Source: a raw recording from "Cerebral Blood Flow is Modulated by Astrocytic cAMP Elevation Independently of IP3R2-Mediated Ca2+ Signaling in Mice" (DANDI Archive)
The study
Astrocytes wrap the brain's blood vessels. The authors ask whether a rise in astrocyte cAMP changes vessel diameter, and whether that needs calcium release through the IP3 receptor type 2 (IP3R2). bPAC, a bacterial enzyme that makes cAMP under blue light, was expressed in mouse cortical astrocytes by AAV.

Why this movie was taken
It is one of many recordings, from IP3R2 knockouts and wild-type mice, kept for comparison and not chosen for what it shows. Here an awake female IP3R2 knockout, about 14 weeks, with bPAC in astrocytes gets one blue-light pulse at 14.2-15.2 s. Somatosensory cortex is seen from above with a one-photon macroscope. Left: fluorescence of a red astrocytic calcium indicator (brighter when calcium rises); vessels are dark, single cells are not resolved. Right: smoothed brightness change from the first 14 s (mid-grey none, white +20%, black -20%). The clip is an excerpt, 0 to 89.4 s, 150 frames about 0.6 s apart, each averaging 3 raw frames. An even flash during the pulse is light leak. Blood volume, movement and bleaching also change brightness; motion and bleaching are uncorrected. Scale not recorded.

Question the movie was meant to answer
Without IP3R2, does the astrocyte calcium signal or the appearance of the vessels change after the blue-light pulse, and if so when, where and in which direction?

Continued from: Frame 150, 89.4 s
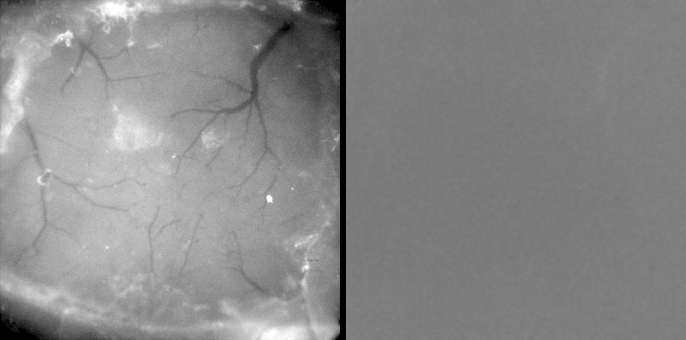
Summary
Cortical astrocytes ensheath blood vessels, whose calibre is set by smooth muscle and pericytes. Here bPAC should make cAMP inside astrocytes lacking IP3R2, while a red indicator reports their pooled calcium. Blood absorbs that glow, so calcium, blood volume and oxygenation all affect brightness.

Before the light (0-13.8 s), the astrocytes gave a flat signal, and several vessels showed passing traces of up to 0.3%. The pulse brightened tissue and window rim together (14.4-15.0 s), mostly by light leak. Once it ended, parenchyma away from the largest trunk was still almost 3% above baseline at 15.6 s, rose to 4% at 16.2 s, halved by about 20 s and reached baseline at about 25 s; tissue beside the trunk rose less than 1%. Afterwards the pooled signal wavered, mostly about a percent below baseline, without local calcium patches.

The vessels darkened briefly at 16.8-18.0 s, then brightened repeatedly from 21 s to the end, every few seconds, most strongly at 36.0 and 39.6 s. Their outlines did not visibly change.

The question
The movie answers this partly. After the pulse the indicator signal of these knockout astrocytes rises, mainly in parenchyma away from the largest trunk, peaking about 1 s after the light and fading over ten seconds: compare 13.8, 16.2, 20.4 and 27.0 s. IP3R2 is therefore not needed for this signal, but whether it is calcium is unproven. Another recording from this mouse, two other knockouts and a wild type in the same dataset rise too, by about 6-17%, so the response here is small and the set gives no sign that knockout abolishes it. Leak hides calcium during 14.4-15.0 s, and raw brightness includes a large camera background, so the true fractional rise could be about three times larger.

The vessels show no lasting dilation or constriction; the trunk's width stays within about 4% in averaged views. Their early dark trace is partly expected, because blood carries no indicator and lags brightening tissue, though slightly more blood may add to it. Later bright waves are opposite to dilation and reverse within seconds. Small calibre changes or unsynchronised single-cell events would be missed, and cAMP is unmeasured.

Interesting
1. The post-pulse rise still grows after the light ends and takes seconds to decay, while R-GECO1's blue-light artefact relaxes within about a second (PMC3586699). Its regional contrast is much steeper than that of the leak, and vessels darken meanwhile, so blood loss is not its cause. IP3R2-independent calcium entry is plausible; a slower photoeffect of this indicator is not excluded. Confidence that it is real is high, and in its cause low to moderate. Test by giving the same pulse to mice with the indicator but no bPAC, and with a calcium-insensitive red protein.

2. Vessel trees brighten together at intervals of about 2.5-7 s. The trunk lightens across its width without widening, and bright specks stay sharp, so defocus explains the main waves poorly, although slight movement accompanies the one at 63.0 s. Changing blood content or oxygenation, which alter absorption in other work (PMC12119086), fits better. Weaker ripples precede the pulse and the other recordings ripple at different times, so they are probably spontaneous. Motion-tracked imaging with haemoglobin reflectance and two-photon diameter measurement would test this.

3. Late in the movie, tissue and trunk fluctuations rise together, with tissue perhaps trailing by up to one frame. Blood absorption could therefore account for much of the late wavering. Confidence is low at 0.6 s sampling; faster imaging with haemoglobin reflectance would test it.

